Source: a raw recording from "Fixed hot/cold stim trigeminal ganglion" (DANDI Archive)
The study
Larval zebrafish are imaged by two-photon microscopy while flowing water is warmed and cooled in a fixed sequence. The target here is the trigeminal ganglion, which holds the somatosensory neurons of the head. Several planes were recorded per fish, each with its own run.

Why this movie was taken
It is one run of many, not chosen for its content. Fish 53, 6 days old, nac -/-; Elavl3-H2B:GCaMP6s, plane index 4. The indicator sits in neuronal nuclei and brightens as calcium rises; 'vglut' in the file name may mean an unlisted second label. Single panel, one plane; the field may include neighbouring brain and ganglia, and nothing is labelled. 198 frames, 5.4 s averaged in each (brief events are blurred), 0-1073 s; 0.434 µm per pixel, fixed contrast, no motion or bleaching correction. Sideways or depth shifts can mimic activity. Water: 24.9 °C at 0 s, 19.1 at 78 s, 25.5 at 106 s, 31.2 at 173 s, 29.2 at 195 s, 34.3 at 223 s, about 32 until 319 s, 19.0 at 416 s, 18.4 at 499 s, about 25 from 542 to 626 s, about 32 from 657 to 744 s, 25.5 at 811 s, 18.7 at 925 s, 18.4 at 970 s, 29.2 at 1021 s, 25.8 at 1052 s, 32.1 at 1073 s.

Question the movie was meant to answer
Do nuclei in this plane change brightness with water temperature, and if so which ones and when?

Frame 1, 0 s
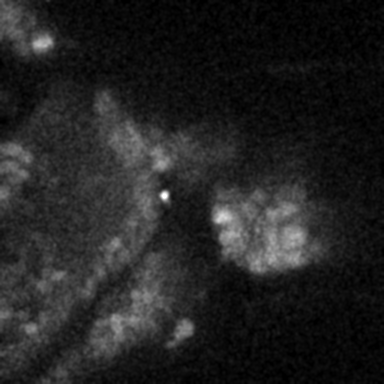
The compact cluster of closely packed neuronal nuclei, set apart from the other tissue by a dark gap, is probably the trigeminal ganglion, while the broader bands of nuclei on the other side of the gap are probably brain and perhaps neighbouring ganglia. Nothing is labelled, so this rests on shape and position.

Trigeminal neurons send one process into the skin of the head and another into the hindbrain. In other work on larval zebrafish, trigeminal neurons that express Trpa1b respond to noxious heat above 37 °C and still do so without that channel, so other transducers such as TRPV1 probably carry the response (PMC12633415). Warming or cooling the skin endings should change firing, calcium enters with the spikes, and H2B:GCaMP6s reports the rise in the nucleus with a lag and a decay of seconds. The water sequence therefore tests whether neurons follow absolute warmth, absolute cold, or the change itself.

The water is now 24.9 °C, a mild starting point. Nuclei in the cluster already differ, with one at the edge facing the gap brightest, but a single frame cannot separate calcium from indicator expression or depth. The small, intense spot beside the presumed brain edge looks unlike its neighbours and may not be a neuron. This frame is the baseline.

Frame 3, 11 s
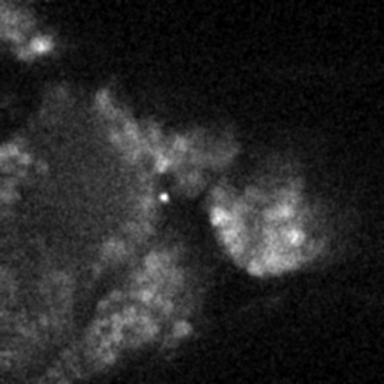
The larva is probably shifting in depth relative to the imaging plane, so most of this change is different cells being sampled rather than neurons firing. Cells of several tissues change together and in one direction through these 11 s: the nuclear band along the presumed brain edge fades, the group of nuclei across the gap resolves into separate cells, and a patch of tissue appears between the brain and the presumed ganglion. Calcium signals would brighten nuclei in place; they would not bring in new tissue or redraw the ganglion's outline. The tissue may be settling after the move to this plane, or responding to the start of cooling; the frames cannot say which.

Within the ganglion, a nucleus on the side away from the brain becomes brighter and more compact, but it could simply have come into focus. The brightest nucleus facing the gap stays bright. The 0 s frame is therefore a poor baseline, and no temperature response can be claimed yet.

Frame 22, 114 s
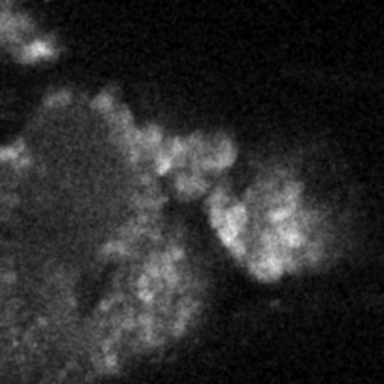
A small group of neurons at the edge of the field, at the end of the nuclear band across the gap and away from the presumed trigeminal ganglion, probably becomes active as the water cools. Its nuclei are absent or dim at 44 s, bright at 65 and 82 s around the 19.1 °C minimum, and faint by 98 s as the water rewarms. Depth shift is a poor explanation for the onset, because the surrounding tissue looks alike before and after it. They could be hindbrain or other ganglion cells, perhaps driven by cold-sensitive afferents; one cooling cannot separate cold from cooling, or temperature from chance.

A second site behaves the same way: in the separate cell group at the opposite end of the presumed brain, the main nucleus brightens to the display limit by 70 s and a dimmer neighbour gains over a third, and both fall back by 98 s. The presumed ganglion's bright nuclei keep their pattern throughout the cooling, so no clear cold response shows there.

A solitary nucleus deep in the presumed brain flares near 93 s, early in rewarming. Between 98 and 114 s, the larva shifts abruptly during warming: the ganglion's outline changes, the intense spot vanishes and the intervening patch resolves into nuclei. The group's absence at 114 s is therefore not independent evidence of falling calcium.

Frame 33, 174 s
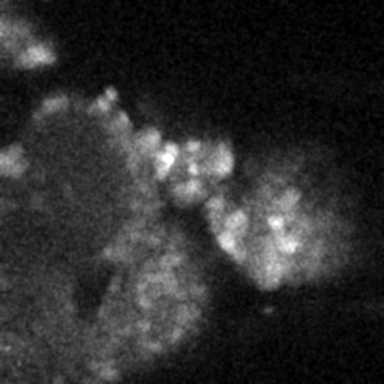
Late in the warming to 31.2 °C, a few neurons outside the ganglion probably start to respond to heat, although the larva moves at the same moment. In the patch between the presumed brain and ganglion, small nuclei stand out at 163 s, and by 174 s several are bright, most strongly one on the brain side. Movement alone does not explain that cell: at 169 s the tissue lies at almost the same depth as at 120 to 131 s, judged by the surrounding nuclei, yet the brain-side nucleus is more than half again as bright at 31 °C as it was at 25 °C. The nucleus nearest the ganglion also brightens, but it tracks the depth change and shows no such excess.

One ganglion nucleus, on the side away from the brain, is no brighter at 169 s than at 25 °C, then becomes brighter and more compact at 174 s. That late step would suit a heat threshold, but the tissue has moved further by then, so this remains a candidate.

The brief dimming of the patch at 153 s, with a small spot appearing beside it, is probably a depth excursion, because the whole tissue changes with it.

From 114 to 142 s, the ganglion's pattern barely changes, so early warming evokes no clear response. The test is whether these same nuclei dim on cooling and brighten at 34.3 °C.

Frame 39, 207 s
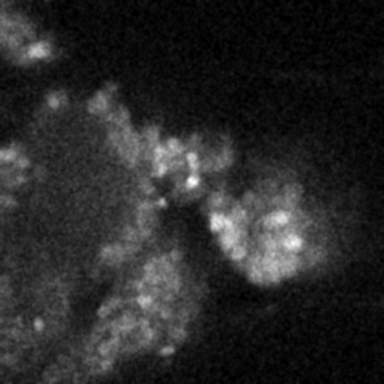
A neuron on the patch's deep side, next to the gap, probably responds to heat after a delay. It becomes bright and compact by 191 s, after the 31.2 °C peak, and stays bright to 207 s although the tissue has by then moved back to about the depth seen at 103 s, when the same place was about a third as bright at 25 °C. Refocusing therefore does not explain it.

The nucleus nearest the ganglion gives no such evidence. It brightens to about 185 s, when the tissue is displaced furthest, then dims by 196 s as the tissue returns, so depth accounts for its course. From 174 to 191 s the water cools slightly, toward 29.2 °C; the brightest brain-side nucleus and the ganglion's candidate stay bright, so this mild cooling does not clearly switch them off.

From 196 s the larva drifts progressively in depth: brain-edge nuclei fade, the dark cleft inside the presumed brain changes shape, the band across the gap resolves into nuclei, and the ganglion shows a rearranged set. The ganglion candidate therefore dims by 207 s while the water rewarms to roughly 32 °C, which probably reflects lost focus and neither confirms nor excludes heat sensitivity there.

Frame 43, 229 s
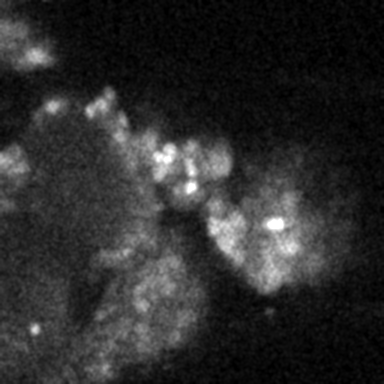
A ganglion neuron probably responds to heat as the water approaches its 34.3 °C peak at 223 s. One nucleus in the ganglion's half away from the brain brightens from 212 s, jumps by 218 s and is the brightest in the ganglion by 229 s. At 218 s it is about half again as bright as at 25 °C with the tissue at similar depth, while the bright neighbour nearer the ganglion's deep end does not change, so this is more than refocusing. A lagging H2B:GCaMP6s signal from strong warming could look like this. The nucleus at the edge facing the gap flares at 218 s, also beyond its level at 25 °C, but the shift then carries it out of focus and hides how long the response lasts.

An isolated nucleus deep in the presumed brain brightens abruptly at 212 s and stays bright, and another at the front rim of the dim central region does the same through 229 s. The surrounding tissue barely changes at that step, so activity is plausible, perhaps downstream of heat-sensitive afferents.

In the patch, the deep-side nucleus stays bright throughout and the brain-side nuclei brighten again by 229 s, as a repeated heat response would predict. Brain-edge nuclei sharpen, the band across the gap blurs and the ganglion's tip narrows, so the larva is also drifting back in depth. The next test is whether these cells stay bright or adapt during the plateau near 32 °C.

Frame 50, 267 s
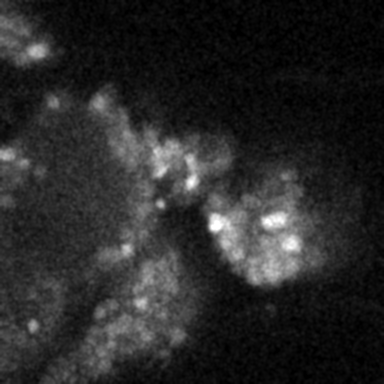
Several heat-responsive cells probably stay active into the plateau near 32 °C, although the larva is drifting slowly in depth again. The ganglion's best heat candidate stays bright at 234 s, dims slightly by 240 s as the water falls from its 34.3 °C peak, and at 267 s is still clearly above its brightness at 25 °C with the tissue at similar depth. From 251 s a second nucleus appears against it on the gap side, making a two-lobed pair, so its later brightness is not purely one cell's signal.

The nucleus at the edge facing the gap brightens steadily from 251 to 267 s. Part of this is refocusing, because a nucleus there was also bright at 24.9 °C. However, at similar depth it is now about a fifth brighter than at 25 °C, so sustained warmth probably adds to it. The patch's deep-side nucleus also stays bright.

Meanwhile the brain-side patch nuclei and the patch's rounded outer part fade, a small spot emerges at the brain edge, and the ganglion's lower outline shifts; these changes go together and suit depth. The isolated deep brain nucleus stays visible but is dimmer by 267 s, which is ambiguous.

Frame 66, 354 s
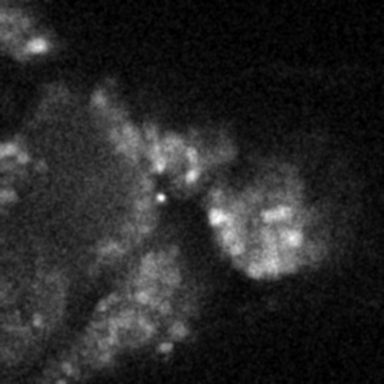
The ganglion's heat candidate adapts while the water stays warm. The two-lobed pair dims by about 310 s, mostly in the original candidate, while the water is still near 32 °C. The tissue holds a nearly constant depth over these moments and the neighbouring nuclei do not change, so falling calcium fits better than lost focus. By 316 s the candidate is only slightly above its level at 25 °C, and cooling after 319 s removes little more. The nucleus facing the gap behaves differently: it stays bright through the plateau and declines only modestly as the water cools to roughly 27 °C by 354 s.

In the presumed brain, a solitary nucleus, probably the deep one noted earlier, stays visible through the plateau, flares at 327 s and fades by 354 s. A brief calcium event near cooling onset is possible, but one peak is not enough. The solitary nucleus at the front rim of the dim central region, bright near the 34.3 °C peak, brightens again at 310 s and is lost by 327 s, as a warmth-driven cell might.

By 354 s nuclei appear at the outer margin and far end of the band across the gap, where the earlier cold candidates lay. The tissue has also shifted, and the intense spot sharpens, so refocusing may reveal them. The coming 19 °C minimum tests whether they brighten again.

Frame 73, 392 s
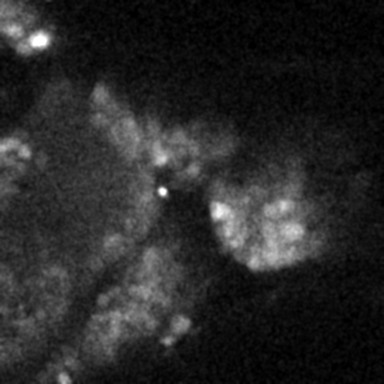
Cooling through roughly 27 to 22 °C brings a graded loss of signal in the patch between presumed brain and ganglion, which fits falling calcium in warmth-driven cells. Its nucleus on the deep side, next to the gap, is bright until about 359 s and dim by 381 s, while the brain-side nucleus dims less. However, the patch's outline softens too and the whole tissue drifts sideways, so a slow depth change may contribute.

The ganglion shows no comparable switch-off. Its gap-facing nucleus stays bright, which argues against simple warmth-following there, while the two-lobed pair and the bright nucleus beside it soften only modestly.

Two places could hold cold-activated cells. In the separate cell group at the opposite end of the presumed brain, one nucleus brightens from about 381 s and a neighbour becomes distinct. At the far end of the band across the gap, a nucleus brightens near the earlier cold candidates, but the drift also brings it into the field. Neither response is secure before the minimum.

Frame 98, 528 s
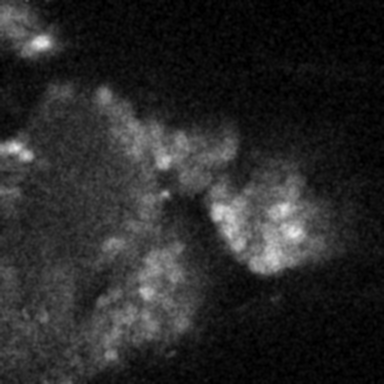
The second cold minimum strengthens the case for cold-activated cells in two places. In the band across the gap, one margin nucleus, fainter than its neighbour at 392 s, outshines it at 414 and 436 s, and several far-end nuclei brighten by 414 s, as the water reaches 19 °C. The margin nucleus is brighter than at milder temperatures with the tissue at similar depth. These cells weaken from about 440 to 458 s although the water stays near 18 to 19 °C, which suggests adaptation, though a depth change may contribute. In the separate group at the opposite end of the presumed brain, two nuclei instead stay bright through the whole cold period and fall on rewarming, a sustained response.

In the ganglion, a nucleus at its narrow end switches on between 447 and 458 s, becoming about four times brighter than its surroundings had been, and stays on until about 507 s, when rewarming begins. The tissue hardly moves at its onset, and this site is dark at other temperatures at the same depth, so this is calcium rather than drift. The onset lags the arrival at 19 °C by over 30 s, so cold need not be its direct trigger. The gap-facing nucleus and the two-lobed pair remain visible throughout the cold, so neither is switched on by warmth alone.

At 512 to 517 s, as rewarming starts, a solitary nucleus deep in the presumed brain flares strongly. By 528 s, refocusing makes the band's changes unreliable.

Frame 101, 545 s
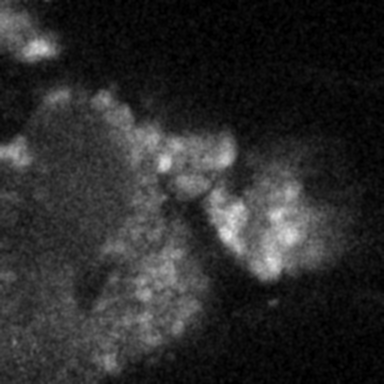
The larva is drifting steadily in depth as the water rewarms from about 18 to 25 °C, so most of the change reflects newly sampled cells. The brain-edge nuclei sharpen, the dark cleft inside the presumed brain opens, and the intense spot fades. A similar shift, also with loss of the spot and sharpening of the patch, came during the first rewarming (98 to 114 s). Displacement is therefore probably tied to temperature, through expansion of the mounting or movement of the fish, and can imitate a repeatable thermal response.

The patch nucleus nearest the ganglion shows this well. It brightens progressively to 545 s, as it did near 185 s, but the patch's outer end sharpens with it, and its brightness is what this depth gave before at other temperatures. It is therefore a poor candidate for warming-driven firing. The patch's brain-side nucleus stays at its mild-temperature level, far below its brightness at 31 °C at similar depth, so warming to 25 °C does not activate it.

In the ganglion, brightness is redistributed among gap-facing nuclei while the bright outer nuclei soften modestly, with no secure warming response. One bright nucleus in the band across the gap dims, equally ambiguously.

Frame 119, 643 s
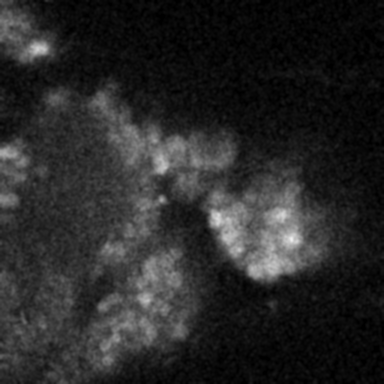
The larva's depth relaxes slowly while the water holds near 25 °C, so this plateau shows how much the nuclei can change without a temperature step. Brain-edge nuclei soften, the band across the gap loses its outer margin while nuclei resolve beside the cleft, and the intense spot returns from about 594 s. Two movements can be told apart. The sideways position holds almost steady here and follows water temperature closely across the recording so far, whereas depth jumps during a warming step and then decays over about a minute or two. That pattern suits thermal expansion of the mounting or tissue followed by relaxation, and means a depth artefact can look like a transient response to warming.

The patch nucleus nearest the ganglion stays bright to about 561 s, then fades. The patch's outer end and oval group soften with it, so lost focus explains this better than adaptation.

In the ganglion, the brightest gap-facing signal moves toward the patch end by 594 s, probably reflecting different nuclei being sampled, while two nuclei on the outer side stay bright. Between 626 and 643 s, early in the new warming, only the gap-facing nucleus at that end stands out more, too slightly to count as a heat response.

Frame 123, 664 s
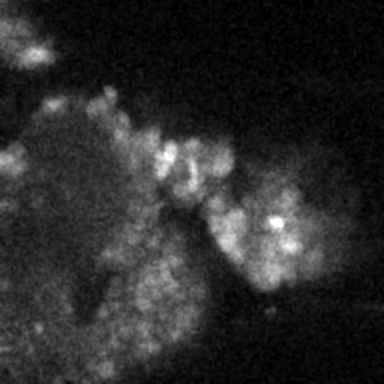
A ganglion neuron responds to heat as the water reaches about 32 °C. On the side away from the brain, one nucleus is moderately bright through 654 s, becomes more compact by 659 s, then jumps to the brightest in the ganglion at 664 s, about a third brighter than at 25 °C with the tissue at similar depth, while its similarly bright neighbour barely changes. A nucleus in this region also brightened near 174 and 229 s, so this is a third, selective rise during heating. Its late onset would suit a thermal threshold, plus the indicator's lag.

In the patch, brain-side nuclei brighten progressively from 654 s to nearly twice their level at 25 °C and similar depth, so heat-driven activity is likely there too. A narrow streak also grows from a spot at 648 s; it may be two or more stacked nuclei, since one round nucleus would not be that shape. Brain-edge nuclei sharpen, the intense spot disappears and the ganglion's lower end softens, so a depth shift accompanies these responses and adds to them. The gap-facing nucleus that stood out at 643 s fades, but the shift takes it out of focus, so its fading says nothing about warmth.

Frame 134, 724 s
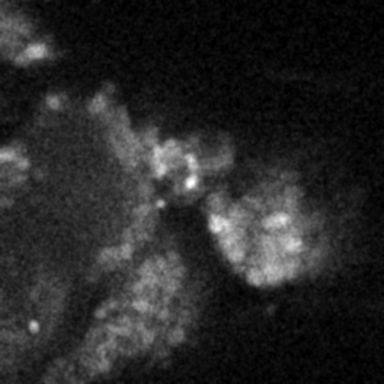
The ganglion's heat candidate relaxes while the water stays near 32 °C, as an adapting heat neuron would. It stays bright through about 680 s and dims slightly by 686 s, while the tissue looks fairly still. After that the larva drifts in depth: the intense spot returns by 697 s, the patch's outer part fades, and the candidate broadens into a two-lobed shape. At 703 s it is still brighter than at 25 °C at similar depth, but by 724 s it is nearly back to its mild-temperature level for that depth although the water is still about 32 °C, so calcium has probably fallen as well as focus.

In the patch, the nucleus at the streak's deep end begins brightening by 686 s, before the obvious shift, and stays bright afterwards, more than twice its level at 25 °C and similar depth. The deep-side patch nucleus also brightened late near 191 s, so this is a repeated, delayed and sustained heat response. A solitary nucleus deep in the presumed brain and one at the front rim of its dim central region are bright again too.

The two-lobed shape, the brightening gap-facing nucleus, the fading patch and the small spot at the brain edge all recall the plateau at 251 to 267 s. Displacement is therefore partly locked to the warming cycle, so repetition alone proves little; the excess brightness at similar depth is the stronger evidence.

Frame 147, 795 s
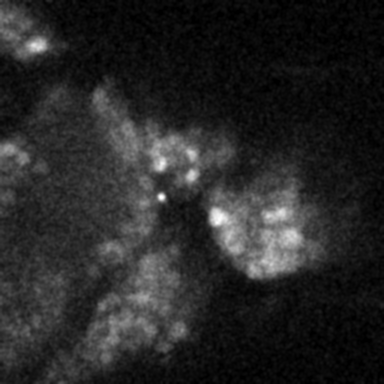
Cooling from about 32 °C toward roughly 27 °C probably begins to lower activity in some warmth-driven patch cells, although slow displacement again limits the case. The deep-side patch nucleus stays bright through about 763 s, then dims by 795 s, as at 359 to 381 s in the earlier cooling. The brain-side nucleus instead peaks at 763 to 773 s before weakening, so the patch cells do not follow temperature together.

At the ganglion's narrow end, a nucleus flares at 763 to 773 s, near 30 °C, then goes dark. The tissue hardly moves over these samples, so this is a brief calcium event, in the place where a nucleus was active in the cold at 458 to 507 s. If it is the same cell, it is not a simple cold detector; it could respond to cooling, or fire for other reasons. The gap-facing nucleus brightens after 746 s and stays high to 795 s, matching its level in the earlier warm plateau at similar depth, while the two-lobed pair changes little.

The solitary deep brain nucleus, bright to 746 s, falls sharply by 763 s and is lost by 795 s. It also faded early in the previous cooling, and nothing so persistent stood there at 25 °C at similar depth, so a warmth-related signal is likely. It is not exclusive to warmth, since a nucleus in nearly the same place flared at 512 to 517 s near 20 °C. The tissue also drifts sideways, the intense spot sharpens and a margin nucleus emerges in the band across the gap, as at 354 s.

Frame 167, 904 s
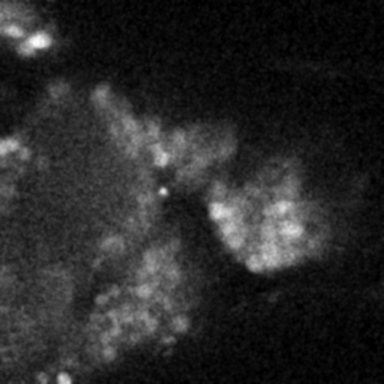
Cooling from about 27 toward 20 °C switches off the patch's two deep-side nuclei. Both are bright at 795 s, weaken by 812 to 833 s and are no longer distinct by 866 s. At 851 to 867 s the tissue has returned to about the depth it had near 347 s in the earlier cooling, when the nucleus next to the gap was nearly twice as bright at 27 to 28 °C, so falling calcium in warmth-driven cells explains this better than lost focus. The brain-side nucleus persists.

In the ganglion, a nucleus at its narrow end is bright only at about 888 to 893 s, while its surroundings barely change. A brief calcium event fits better than drift, and the location matches the event at 458 to 507 s in the cold and the one near 763 s at about 30 °C. All three fall during or after cooling, so cooling may matter more than absolute cold, though spontaneous firing cannot be excluded. The gap-facing nucleus fades modestly after 812 s, as it did in the earlier cooling, while the others largely hold.

A second nucleus becomes distinct by 904 s in the separate group at the opposite end of the presumed brain, echoing 392 s and strengthening that cold candidate. Far-end nuclei in the band also reappear, though sideways drift helps bring them into the field. A deep brain nucleus flares near 833 to 855 s and fades, with no clear thermal link.

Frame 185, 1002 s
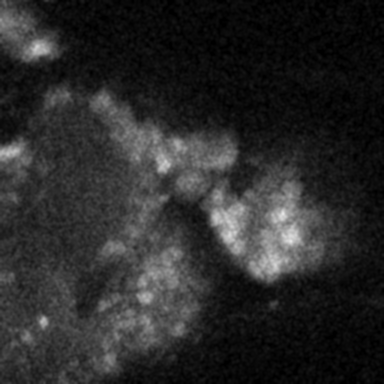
A neuron at the ganglion's narrow end is active again in late cooling and cold. Its nucleus, bright at 888 s and indistinct at 904 s, is strongly bright at 920 s as the water nears 18.7 °C, dips near 930 s, brightens again by 942 s, fades through 953 s and is lost by 970 s, while still cold. This site's brightness does not vary with tissue depth, so a small depth excursion does not explain it. With the 458 s event in the same place this supports a response to cooling or cold that adapts, but the event near 763 s came at about 30 °C, so cold alone is not what drives it.

In the separate group at the opposite end of the presumed brain, two nuclei brighten by 911 s and stay high until rewarming near 980 s, the third such response and the most consistent cold signal in the field. In the band across the gap, far-end nuclei and one at the outer margin also brighten by 920 s and weaken from 953 s, recalling the second cooling.

By 986 s, early in rewarming, the gap-facing nucleus is brighter and more compact, a possible brief response, and at 991 s a nucleus in the small cluster beyond the dim central region flares. By 1002 s, near 25 °C, the larva has shifted: the spot vanishes, the patch's oval group separates and the ganglion is redrawn. The same change accompanied both earlier rewarmings, so displacement is probably tied to the thermal cycle, and no warming response is secure.

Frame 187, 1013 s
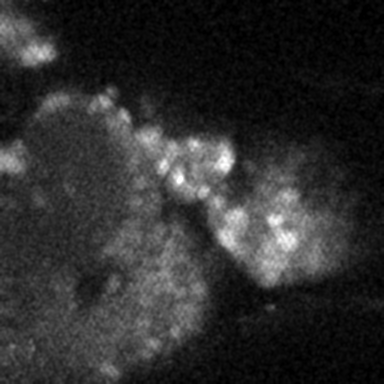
The larva is moving through depth quickly as the water warms from about 25 toward 29 °C, so most of the change is again different cells being sampled. The patch's oval group merges with the rest by 1008 s, brain-edge nuclei resolve, the band across the gap loses its separate nuclei, and a solitary deep brain nucleus vanishes in one step.

The patch nucleus nearest the ganglion brightens through 1008 and 1013 s, as it did near 185 and 545 s, each time as the tissue reached this depth, so refocusing explains it without any firing. A deep-side nucleus jumps only at 1013 s to become the patch's brightest, while the small neighbour beside the ganglion, already distinct at 1008 s, hardly changes. That selectivity could reflect firing, but a cell entering focus could do the same. The brain-side nuclei, which are well above their mild-temperature level when the water passes 31 °C, have not yet risen.

In the ganglion, the two bright nuclei away from the brain stand out slightly more, while gap-facing nuclei are rearranged and its lower end softens. No heat response is clear there yet; the earlier candidate brightened only near or above 31 °C.

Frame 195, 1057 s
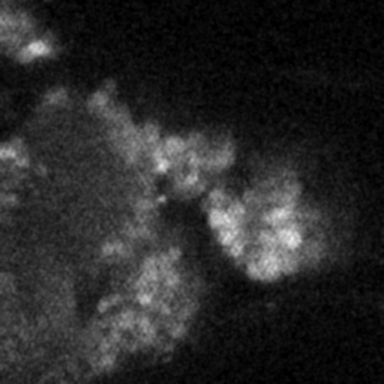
Heat probably drives the brain-side neurons of the patch, but the movement of the tissue makes this less clear than it looks. Between 1013 and 1029 s the larva reaches its most displaced depth of the whole recording, then returns. The nucleus nearest the ganglion brightens strongly to about 1029 s and weakens by 1040 s in step with that displacement; in a neighbouring plane of this fish, where this depth stays in focus, it is equally bright at 19 and 32 °C. Its rise is therefore not a heat response.

The brain-side group brightens more slowly, from 1013 to about 1035 s, and is still bright at 1040 s after the outer nucleus has dimmed, so depth alone does not explain it. In the neighbouring plane the same cells are about twice as bright above 22 °C as below it, which supports warmth sensitivity; the rise trails the 29.2 °C peak at 1021 s, as expected of H2B:GCaMP6s. A small outer nucleus follows a similar course. A deep-side nucleus appears abruptly near 1029 s, but the one noted at 1013 s dims by 1019 s, and the later one lies closer to the ganglion, so different cells are entering focus there.

Ganglion nuclei away from the brain hold steady to 1040 s, so 29 °C evokes no clear response there. By 1051 s, near 25.8 °C, the larva shifts in depth: the ganglion and brain are redrawn, and the patch's final loss of signal cannot be credited to cooling.

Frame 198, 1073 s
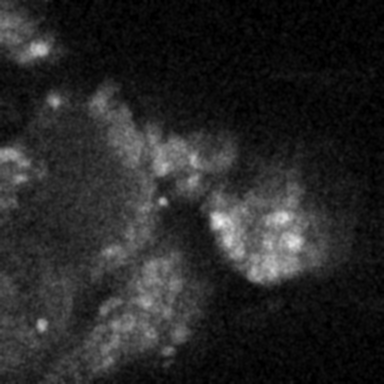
Two solitary neurons in the presumed brain are probably responding to heat as the water approaches 32.1 °C. The deep one, barely detectable at 1068 s, becomes bright and compact at 1073 s, while the one at the front rim of the dim central region sharpens over the same step. The front one is about twice as bright as in cold or mild water at similar depth, and was also bright near 212 to 240 s and 664 to 740 s, so its heat response repeats. The deep nucleus appeared abruptly near 212 s during heating too, but a nucleus in nearly the same place also flared near 93, 512 and 997 s as cold water began to rewarm, so it may respond to warming rather than to heat alone. The larva is still drifting: the intense spot returns from 1062 s, and the ganglion's upper part and the patch's outer part fade.

A small patch nucleus brightens selectively at 1073 s, another possible heat response. The ganglion's outer nuclei and gap-facing nucleus stay bright without a clear jump. The recording ends at this heat peak, so a lagging response could be missed.

Nuclei at the outer margin of the band across the gap emerge by 1062 s, during warming. The earlier cold candidate there rises only briefly, below its level in the cold at similar depth, so refocusing or a brief event adds to its signal without cancelling the cold response.

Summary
Trigeminal neurons sense temperature in the skin of the head and signal to the hindbrain; here nuclear GCaMP6s gives a slow readout of their calcium. The isolated, unlabelled cluster is probably the ganglion. Most of its nuclei do not follow temperature. One nucleus away from the brain brightens selectively during strong heating (218 to 240 s and 664 to 680 s) and fades while the water is still near 32 °C. The gap-facing nucleus is bright at all temperatures but about a fifth brighter in warm water. One at the narrow end is active at 452 to 507, 763 to 773, 888 to 893 and 916 to 959 s, during or after cooling. In the patch between brain and ganglion, brain-side and deep-side nuclei are about twice as bright or more when hot. In the separate group at the opposite end of the presumed brain, two nuclei stay bright through each cold period; cells of the band across the gap brighten in the cold and adapt. The tissue moves with the stimulus: sideways position tracks temperature over about 7 µm, and depth jumps with each warming and relaxes over a minute or two. The patch nucleus nearest the ganglion brightens through that depth change alone.

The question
Yes, for a minority of nuclei, once moments at similar tissue depth are compared. Heat: the ganglion candidate, above about 31 °C, adapting within roughly 90 s; the deep-side patch nucleus, which rises late and stays bright until the water falls to about 27 °C; the brain-side patch nuclei; the gap-facing nucleus, weakly; and two solitary nuclei in the presumed brain. Cold: the separate group, sustained through 65 to 87, 390 to 510 and 911 to 980 s; and band nuclei at 65 to 82, 398 to 440 and 920 to 953 s, less secure because they lie near the edge of the field. The narrow-end ganglion cell is active mostly in the cold but also near 30 °C, so cooling or spontaneous firing may drive it. Neighbouring ganglion nuclei stay flat. Some bright nuclei reach the display limit, so their changes are minimum values, and the ganglion candidate shows no clear jump in the last heating, which ends at its peak.

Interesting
1. Phasic and sustained warm cells: at a steady depth the ganglion candidate fades from 271 to 316 s at 32 °C, while the deep-side patch nucleus falls much less. They may be different thermosensory types, the patch perhaps another ganglion. Confidence is moderate to high for activity, low for identity; long heat steps plus ganglion markers would help.

2. Solitary nuclei in the presumed brain: the one at the front rim is bright only when hot, whereas the deep site is bright in heat and also flares near 93, 512 and 997 s as cold water begins to rewarm. It could be a central neuron sensing warming, or two adjacent cells. Confidence is moderate; volumetric imaging with heat steps, before and after trigeminal ablation, would test it.

3. Displacement is locked to temperature. Two other fish under the same sequence also shift sideways with temperature, so expansion of the mounting or tissue is likelier than one fish's behaviour. Repetition is certain, cause unknown; mounted beads and a calcium-insensitive nuclear marker would separate movement from calcium.

